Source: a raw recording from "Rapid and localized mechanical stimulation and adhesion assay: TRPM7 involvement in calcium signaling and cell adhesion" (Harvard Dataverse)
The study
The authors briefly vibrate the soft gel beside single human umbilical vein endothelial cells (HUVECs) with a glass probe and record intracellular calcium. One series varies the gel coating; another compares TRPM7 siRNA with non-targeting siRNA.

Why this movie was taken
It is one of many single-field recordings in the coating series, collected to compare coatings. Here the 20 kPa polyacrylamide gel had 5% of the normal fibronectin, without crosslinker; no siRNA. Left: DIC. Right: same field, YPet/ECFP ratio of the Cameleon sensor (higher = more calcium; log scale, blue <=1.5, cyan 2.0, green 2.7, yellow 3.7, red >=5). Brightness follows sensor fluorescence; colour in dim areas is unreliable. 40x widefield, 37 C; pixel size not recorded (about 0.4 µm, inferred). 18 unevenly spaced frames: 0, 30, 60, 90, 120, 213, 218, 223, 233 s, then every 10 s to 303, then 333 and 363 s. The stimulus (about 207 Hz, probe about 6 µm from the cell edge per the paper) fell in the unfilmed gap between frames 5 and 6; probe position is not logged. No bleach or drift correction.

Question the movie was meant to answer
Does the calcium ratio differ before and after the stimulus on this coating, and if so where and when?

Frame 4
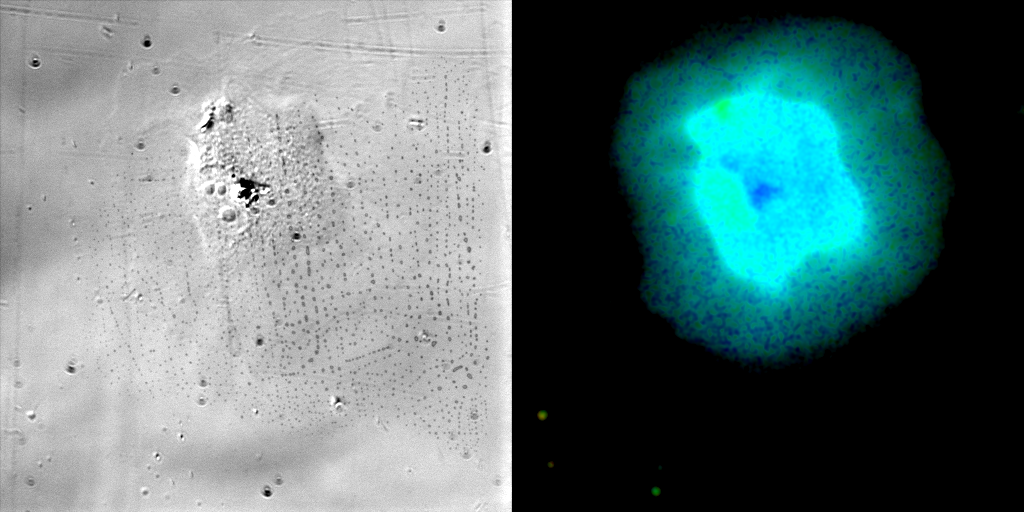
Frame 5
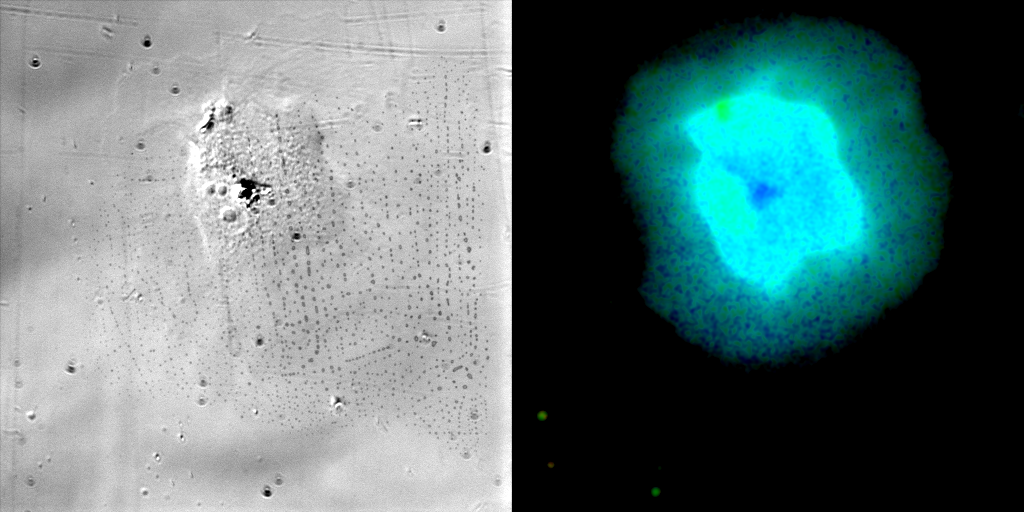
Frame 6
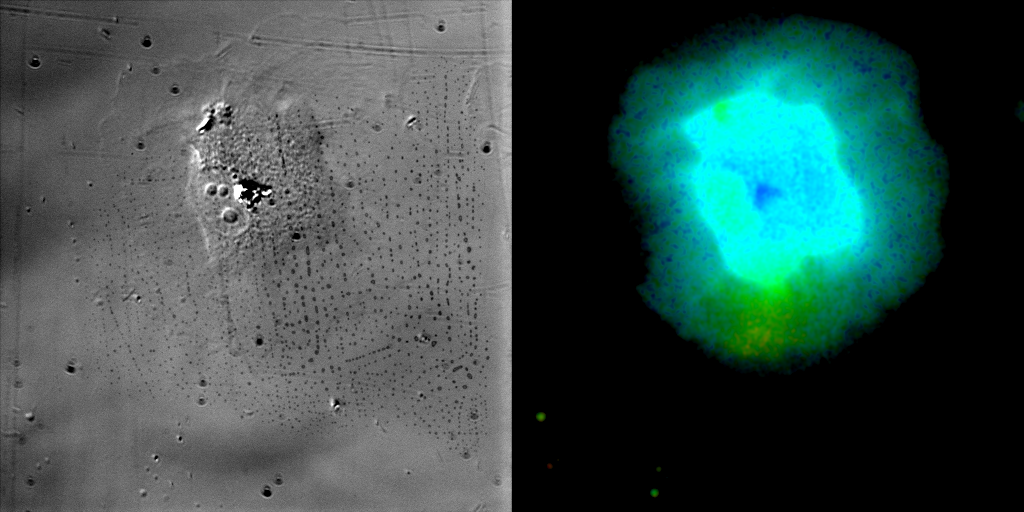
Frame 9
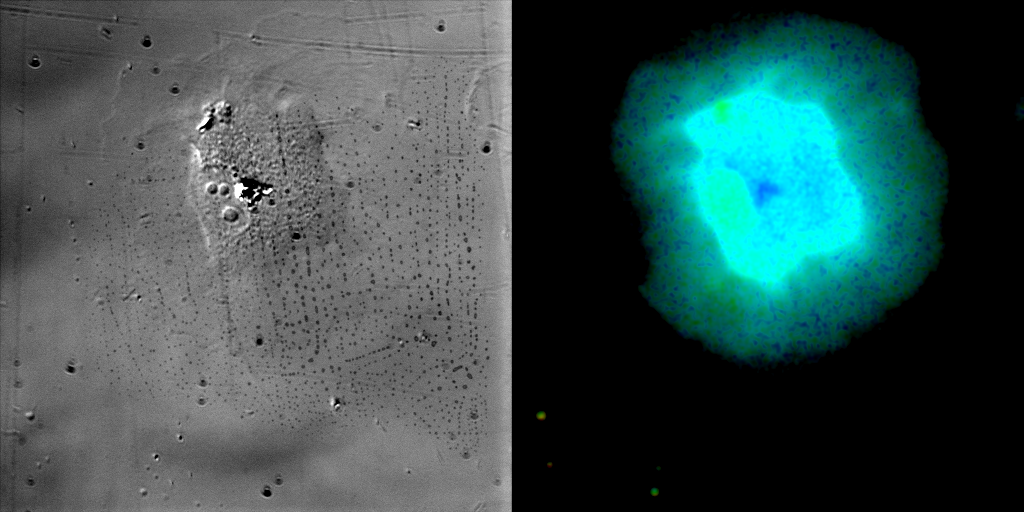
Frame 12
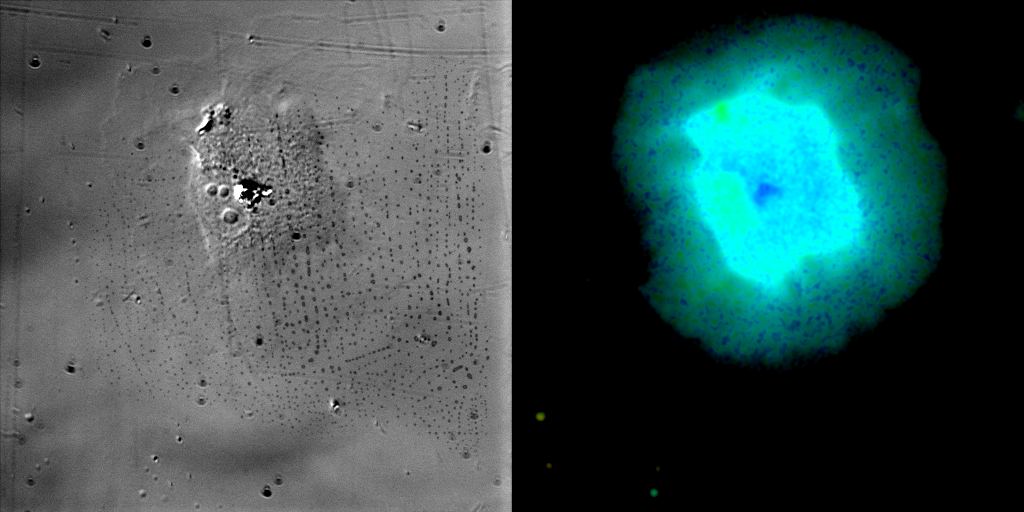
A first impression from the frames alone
Post-stimulus calcium rise confined to one lamella sector, highest just inside the margin. Seen: at 213 s the sector averages about 2.7 (core about 3) against about 1.95 before the gap. It falls with a time constant near 10 s, while most of the body and the remaining lamella stay near 2. Established: earlier work on vibrated gels found mostly global HUVEC responses, which became mainly local after ER depletion or phospholipase C block (PMC3203865). Inference: brief peripheral entry that failed to recruit regenerative ER release, possibly because sparse, uncrosslinked fibronectin transmits little force or because buffering is strong. An earlier wider spread could be hidden in the unfilmed gap.

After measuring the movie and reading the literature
Brief local calcium rise near one cell edge
When filming resumed after the gel beside it was vibrated, this blood-vessel cell showed raised calcium in only one patch near one edge, gone within about 20-30 seconds, which is the kind of local response the source paper already calls typical.

The observation is real; its proposed cause is untested. No recording here shows the probe, the stimulus itself, the raw channels, or a cell without calcium or stores, so what follows is about where and when the ratio rises.

Before the gap the lower lamella is flat. At 213 s one lower sector averages 2.66 against about 1.98, with a core of 2.96, and is near baseline by 233-243 s. Far from it the ratio changes by only 1-2%. The patch slightly enters the lowest tip of the thick body, and a 3-6% residue lingers on the left to about 263 s. The centre decays with a time constant near 9 s, the dim left flank 20-26 s. Drift, smoothing and colour clipping do not produce it: unsmoothed medians agree, and a margin that loses 27% of its brightness shows no ratio change. The unfilmed gap could still hide an earlier wider spread.

The local pattern is seen in 4 of 4 low-fibronectin cells opened: the far third rises only 0.03-0.07 as much as the near third. It is not always small. The strongest of the four reaches 45% of its area and raises its middle third by 20%. One full-fibronectin cell starts local and becomes cell-wide. One uncoated-gel cell shows nothing, but sits at the bottom of the display scale. All five responding cells peak on the lower side of the image, as a probe approaching from one side would give, and none of 31 pre-stimulus frames shows such a patch.

The best account is the usual one: the gel is strained most beside the probe, and calcium rises there and is cleared. A wave hidden in the gap is unlikely, about 10%. Against it, the far third is at baseline and imaging resumed right after the probe was lifted; for it, this cell and one other were already falling when imaging resumed. A small wound is not excluded, since the DIC image is too dominated by fixed specks to test it.

Failed ER recruitment, strong buffering and weak force transmission were not tested. The source paper states that a transient rise near the probe, weaker farther away, is typical on full fibronectin, and plots its size by coating (Fig 4C). The group's earlier paper found local responses in 20% of untreated controls, and after a channel blocker or myosin inhibition as well as after store depletion. What is left is only whether coating changes how often responses spread. Four cells against one cannot answer that.

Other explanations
1. A wider wave already decayed inside the 93 s gap: about 10%. For: this cell and one other of the 4 low-fibronectin cells are already falling at the first frame. Against: the far third is at 1.01; imaging resumed immediately after the probe was lifted; 2 of 4 low-fibronectin cells are still rising locally at the first frames with far thirds at 1.01-1.02; in the one full-fibronectin cell the global phase came 20-50 s after resumption. Only continuous imaging can settle it.
2. Small membrane wound as the source: about 8%. For: local rise and quick decay. Against: sector brightness stays about 0.98 of baseline afterwards and the probe is described as 6 um away. The DIC test is not informative: sector correlation 0.86 across the gap against 0.90 before, with control rims falling as much or more and fixed optical specks dominating. Not excluded.
3. Motion, focus, background, smoothing or colour artefact: <3%.
4. Spontaneous transient: <3%; 0 of 31 pre-stimulus frames. Baseline sampling every 30 s could miss a 20 s event, and there is no sham control.
5. Sparse fibronectin makes the response local: cannot tell. 4 of 4 local against 0 of 1, while the paper calls local responses typical on full fibronectin.

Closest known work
Nearest: PMC4422584 (opened; the source). Same dataset, sensor, stimulus and local transient. Left over: it does not, in the passages read, score spread by coating.

PMC3203865 (opened): same group, HUVECs on full-fibronectin gels, horizontal vibration. It named and illustrated local responses: 80% global and 20% local in controls; Gd3+, thapsigargin, U73122 and ML-7 gave mostly local responses, and EGTA abolished the response in most cells. Same kind of event; device and coating differ. The first reader omitted the 20% local controls and the Gd3+ and ML-7 results, so locality does not point specifically to missing ER release.

PMC11213468 (passages read): localised TRPV4 calcium entry in flow-aligned endothelial cells; a different, sustained stimulus.

PMC8429465 (search entry only): TRPM7 calcium entry at membrane microdomains; a different stimulus.

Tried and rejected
- Drift, focus, smoothing, colour clipping: do not produce the patch.
- DIC as a test for a wound: uninformative, fixed specks dominate.
- A travelling wave from the leftward centroid shift (x 255 to 231 px): not supported; the left flank starts raised and decays slowly, and dim-area bias may contribute.
- Image-vertical thirds replaced by thirds along the axis to each peak, because the vertical split cut across one cell's patch.
- Opposite channel changes: not testable, brightness definition unknown.
- Searches for adhesion-dependent spread returned nothing closer than this group's two papers.

